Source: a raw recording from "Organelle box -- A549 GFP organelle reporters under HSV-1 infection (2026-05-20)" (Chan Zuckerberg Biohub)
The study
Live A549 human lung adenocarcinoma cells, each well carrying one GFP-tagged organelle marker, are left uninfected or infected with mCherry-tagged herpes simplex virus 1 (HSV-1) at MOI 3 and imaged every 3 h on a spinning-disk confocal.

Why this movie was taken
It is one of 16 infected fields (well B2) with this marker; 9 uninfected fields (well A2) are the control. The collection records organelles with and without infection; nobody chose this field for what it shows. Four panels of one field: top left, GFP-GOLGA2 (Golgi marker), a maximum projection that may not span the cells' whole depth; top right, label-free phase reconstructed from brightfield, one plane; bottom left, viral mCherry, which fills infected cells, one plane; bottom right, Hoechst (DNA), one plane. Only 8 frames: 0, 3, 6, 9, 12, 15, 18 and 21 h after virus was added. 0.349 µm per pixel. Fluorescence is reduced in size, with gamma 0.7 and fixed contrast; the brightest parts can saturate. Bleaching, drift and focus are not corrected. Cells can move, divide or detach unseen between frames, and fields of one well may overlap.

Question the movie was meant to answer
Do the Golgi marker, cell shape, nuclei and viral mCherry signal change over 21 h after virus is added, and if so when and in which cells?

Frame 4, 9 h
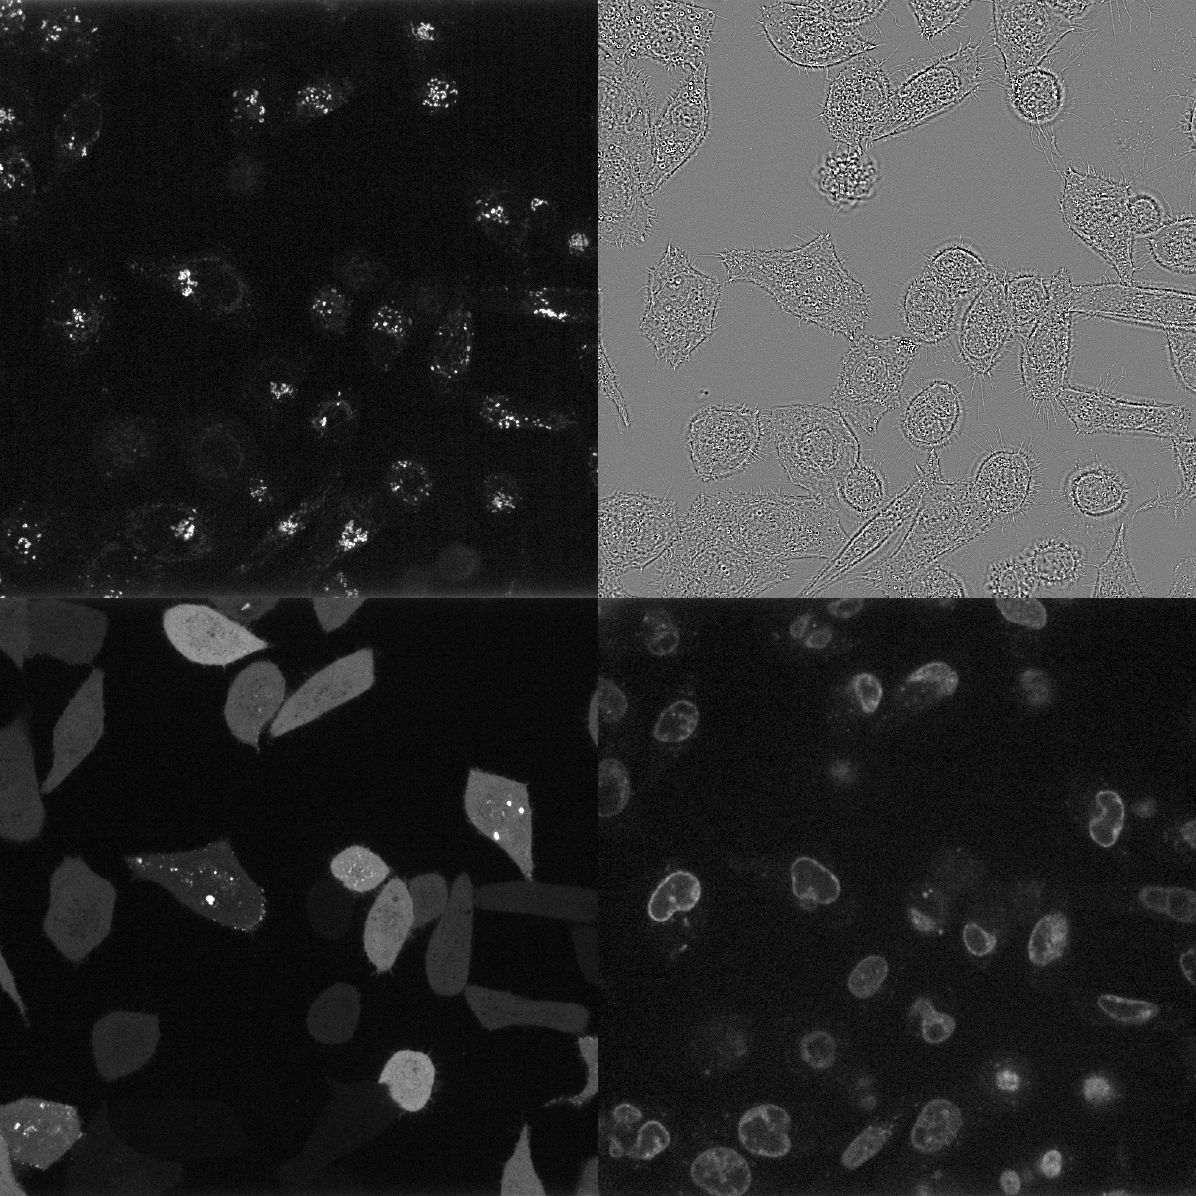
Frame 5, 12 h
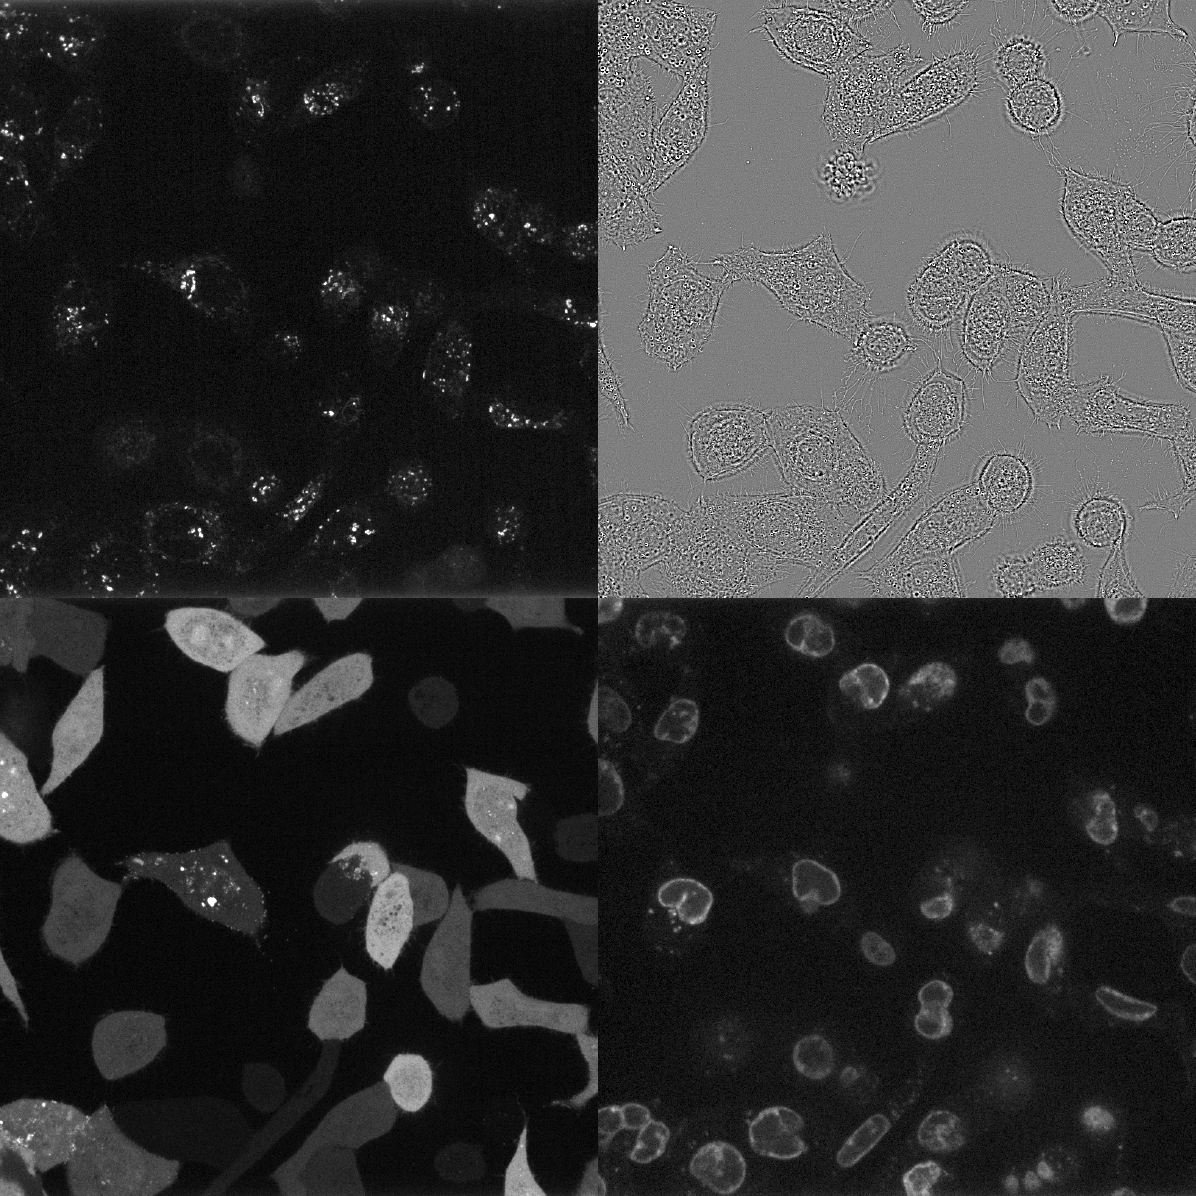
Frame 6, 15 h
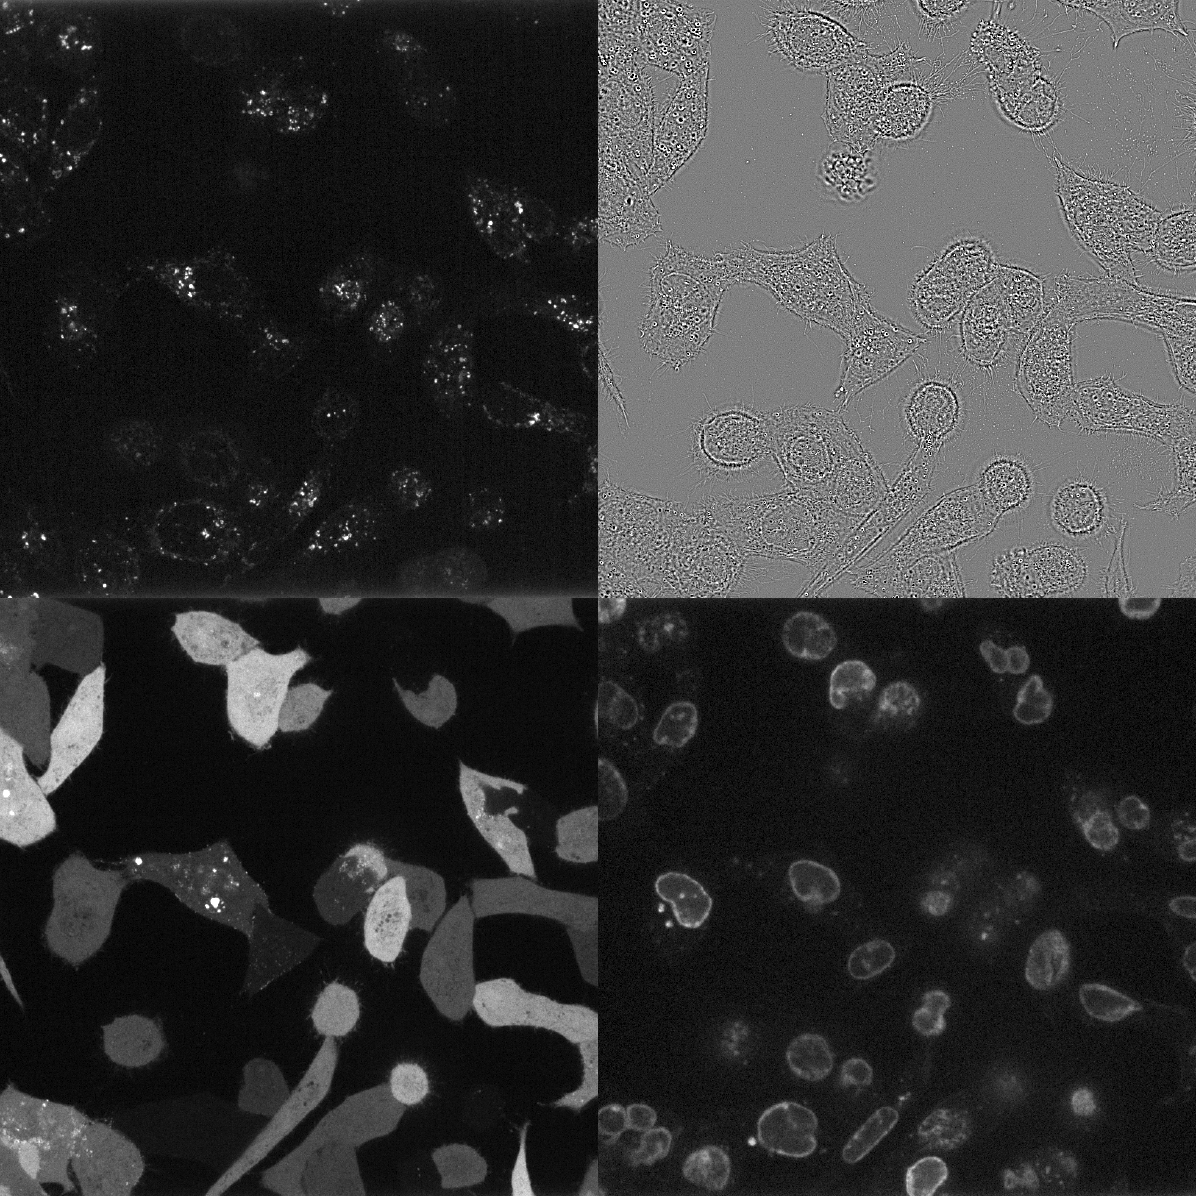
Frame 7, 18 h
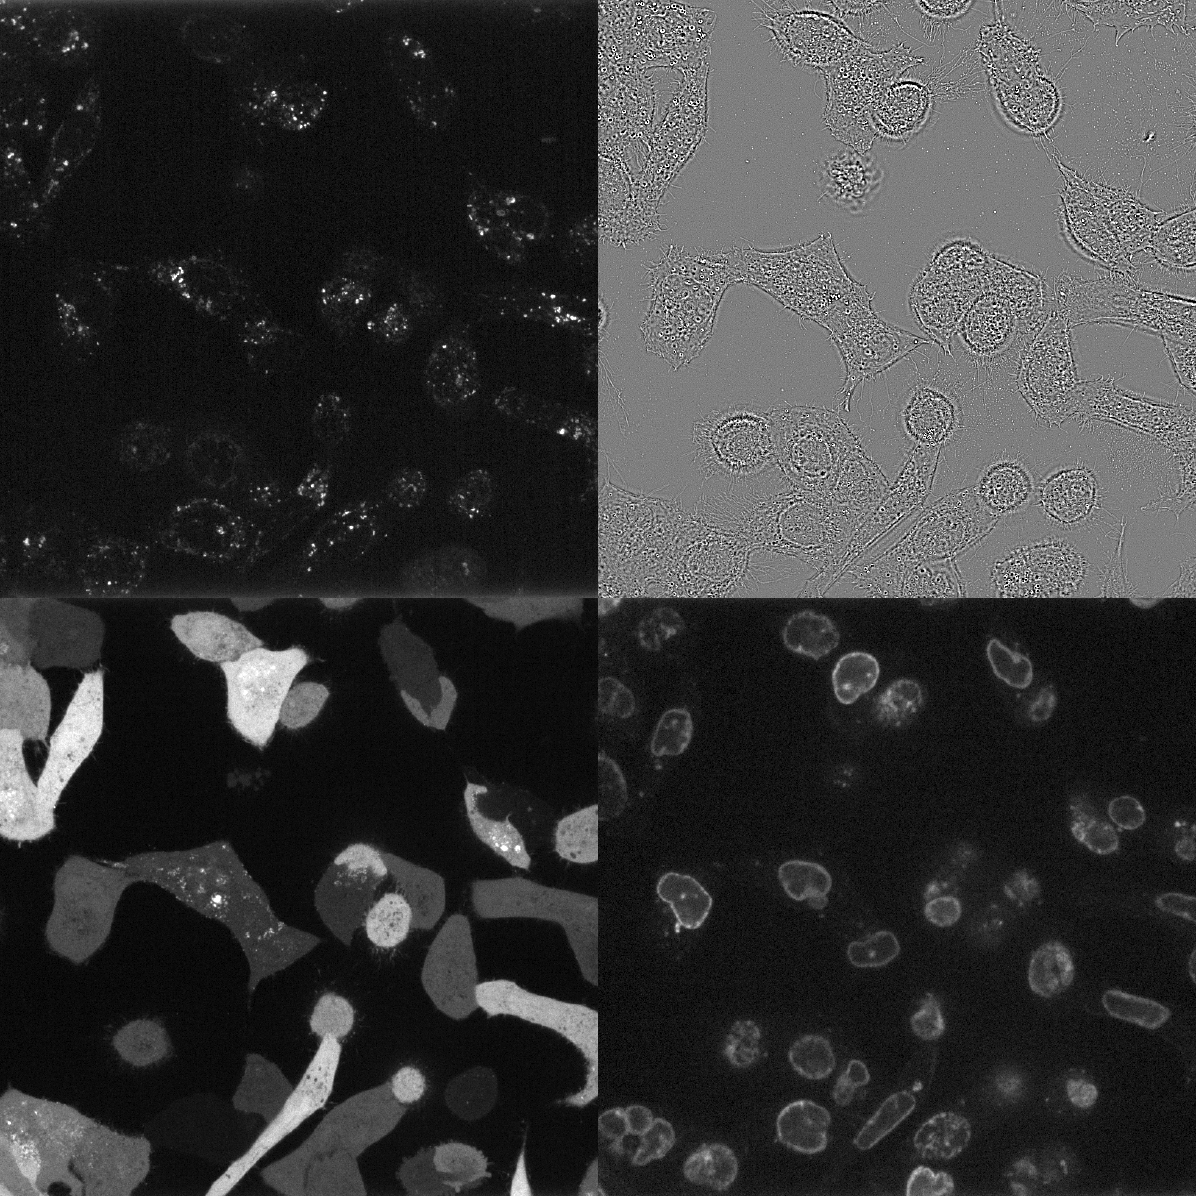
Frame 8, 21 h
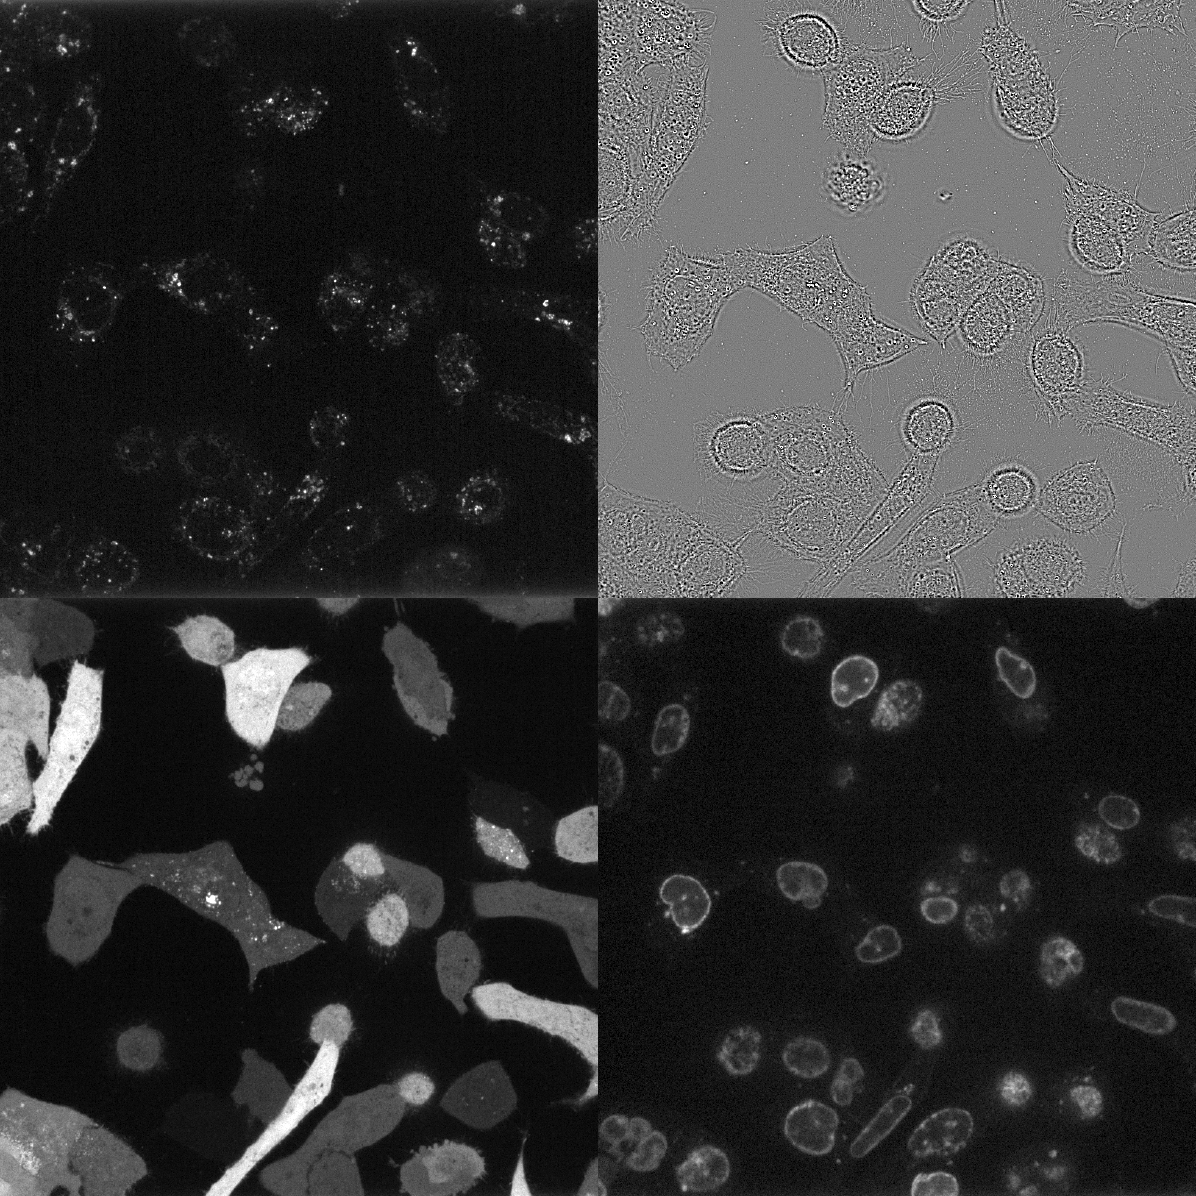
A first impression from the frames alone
Brighter, earlier-expressing cells are indented or reduced to crescents by dark or dim neighbours, which then occupy their footprint. In the frames, a bright central cell caps a dim one from 12 h. The upper-right cell is notched into a crescent at 15 h by a neighbour that lights up only at 18 h. The right-hand punctate cell shows a sharp dark bite at 15 h, is cut into a thin remnant at 18 h, and is compact at 21 h beside a very dim cell. The same geometry at three sites suggests that late or weakly expressing cells spread over, under or into the space of contracting early cells. The notes treat these contacts one at a time. Loss of tension or adhesion in early cells, active crawling by late cells, or the start of cell-in-cell engulfment are all inferences. A brighter cell retreating beneath a neighbour could bring virus into close contact with a late cell.

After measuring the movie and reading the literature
Infected cells overlap; brightness did not pick winners
At three contacts in one herpes-infected field, a bright cell's outline in the imaged plane really is bitten into by a dimmer neighbour with its own nucleus, but over four fields dim cells gained ground in only 49 of 93 measured swaps, so the pattern is not shown to be a rule.

Two limits come first. The viral and DNA channels are one plane, so who lies over whom cannot be tested, and uninfected cells carry no mCherry, so overlap there cannot be compared.

Within the plane, the first reader's three contacts are real. The central bright cell falls from 242 to 103 um2 between 9 and 15 h while its dim neighbour covers 42% of the old footprint by 12 h. The upper-right cell becomes a crescent, and its neighbour, unlit until 18 h, takes 35% and then 47% of its area. At right, a dark cell takes 14, 25 and 31% over three intervals. In 3 of 3 cases the neighbour has its own nucleus, which rules out a vacuole. The central bright cell later regains some ground.

Does this make a rule? Across four infected fields of one well, among touching cells of unequal brightness, the dim cell gained in 49 of 93 clear swaps and the bright in 44. The interval on the dim share, 42 to 63%, leaves room for a modest bias. Interior cells alone gave 20 to 27 and unique pairs 33 to 25. Later onset won 38 of 68.

That automatic test has faults. It recovered one of the three named sites, because very dark winners escape it. I looked at all 41 largest swaps (not blind): 14 were errors, 6 doubtful, and the 21 clear ones split 11 dim, 10 bright. Adding the five hand-measured intervals it missed gives 16 to 10. All seven clear large swaps in the main field favour the dim cell, from four contacts; the other fields give 9 to 10. The first reader therefore described this field fairly, but the extension to a general behaviour is not supported. A cruder test for dark neighbours agrees: lit cells lost 24 times and gained 32, but in the main field 11 against 4.

My account is that infected cells change shape and height at different times and whichever neighbour sits in the plane takes the footprint. It is only moderately supported. The cell with the sharper nucleus won 57 of 93 (29 of 41 at high contrast), but 27 of 47 among interior cells. Losers shrank by more than 10% in only 34 of 93, so contraction is not a general cause. Imaging one slice could itself make a whole cell look like a crescent, and 3 h sampling hides the steps; the bright cytoplasm was not saturated at the sites (median grey 170 or less of 255).

The nearest opened paper is the squeezing-out of Listeria-infected cells (PMC9257086). What is left as new is a description in HSV-1-infected A549 cells, without a winner class or a cause.

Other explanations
1. Late or weak cells actively displace early ones: for, 7 of 7 clear large swaps in the main field (5 of them hand-added, 4 contacts); against, 9 dim to 10 bright in the other fields and 38 of 68 for later onset. As a general rule about 10%; at these particular sites it remains open.
2. Vacuole or out-of-plane part of the same cell: against, a second nucleus at 3 of 3 sites. Under 5%.
3. Single-plane slicing: a real neighbour, but the bright cell is not truly reduced and continues above or below the bite. Likely to contribute; not separable without z-stacks. About 20% as the sole account.
4. Cell-in-cell engulfment: one suggestive picture, B_2_14 at 9 h, a dark area ringed by a bright giant cell; main-field partners keep an open outer border. About 5%.
5. Fusion: steps of 4-5x last from 12 to 21 h at the central site. The upper-right pair converges in brightness (0.244 and 0.167 at 21 h) but keeps a border. Under 5%.

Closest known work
Nearest opened: PMC9257086 (passages), uninfected MDCK cells squeeze and extrude Listeria-infected ones. Same: an infected cell loses ground to a neighbour. Differs: bacteria, confluent sheet, uninfected winners acting together; here the partners at the sites mostly both show virus and no winner class was found.
PMC8979454 (passages): HPV16 E6 keratinocytes undermine and displace normal ones. Similar geometry; the virus-gene-expressing cell wins, in long-term colonies.
PMC6249643 (passages): live label-free imaging of vaccinia, HSV-1 and rhinovirus effects; rounding and contraction mainly for vaccinia; no neighbour overlap in what I read.
PMC5850386 (passages): review of alphaherpesvirus actin changes, US3 stress-fibre loss and protrusions.
PMC2927909 (passages): cells with contact inhibition do not crawl over neighbours.
PMC9031356 and PMC10066035: abstracts only; EHV-1 and glioma migration, extrusion of enterovirus-infected cells.
Left as new: only a description of HSV-1-infected A549 cells replacing each other in one plane, in either direction.

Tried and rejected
First two automatic segmentations (over-split cells, then area jumps) were replaced; a check's large-swap counts (dim 41, bright 36 at >15 um2) were also near even. Brightness 46/93, onset 30/68 for the earlier... i.e. 38/68 for the later, area 49/93 and roundness 44/93 did not predict the winner. A wide-window phase-texture run was redone narrower. Visual check rejected 14 of 41 large swaps, so the automatic counts carry about one-third error at that size. Passage of mCherry puncta between cells was not tested. Uninfected overlap was not measured.

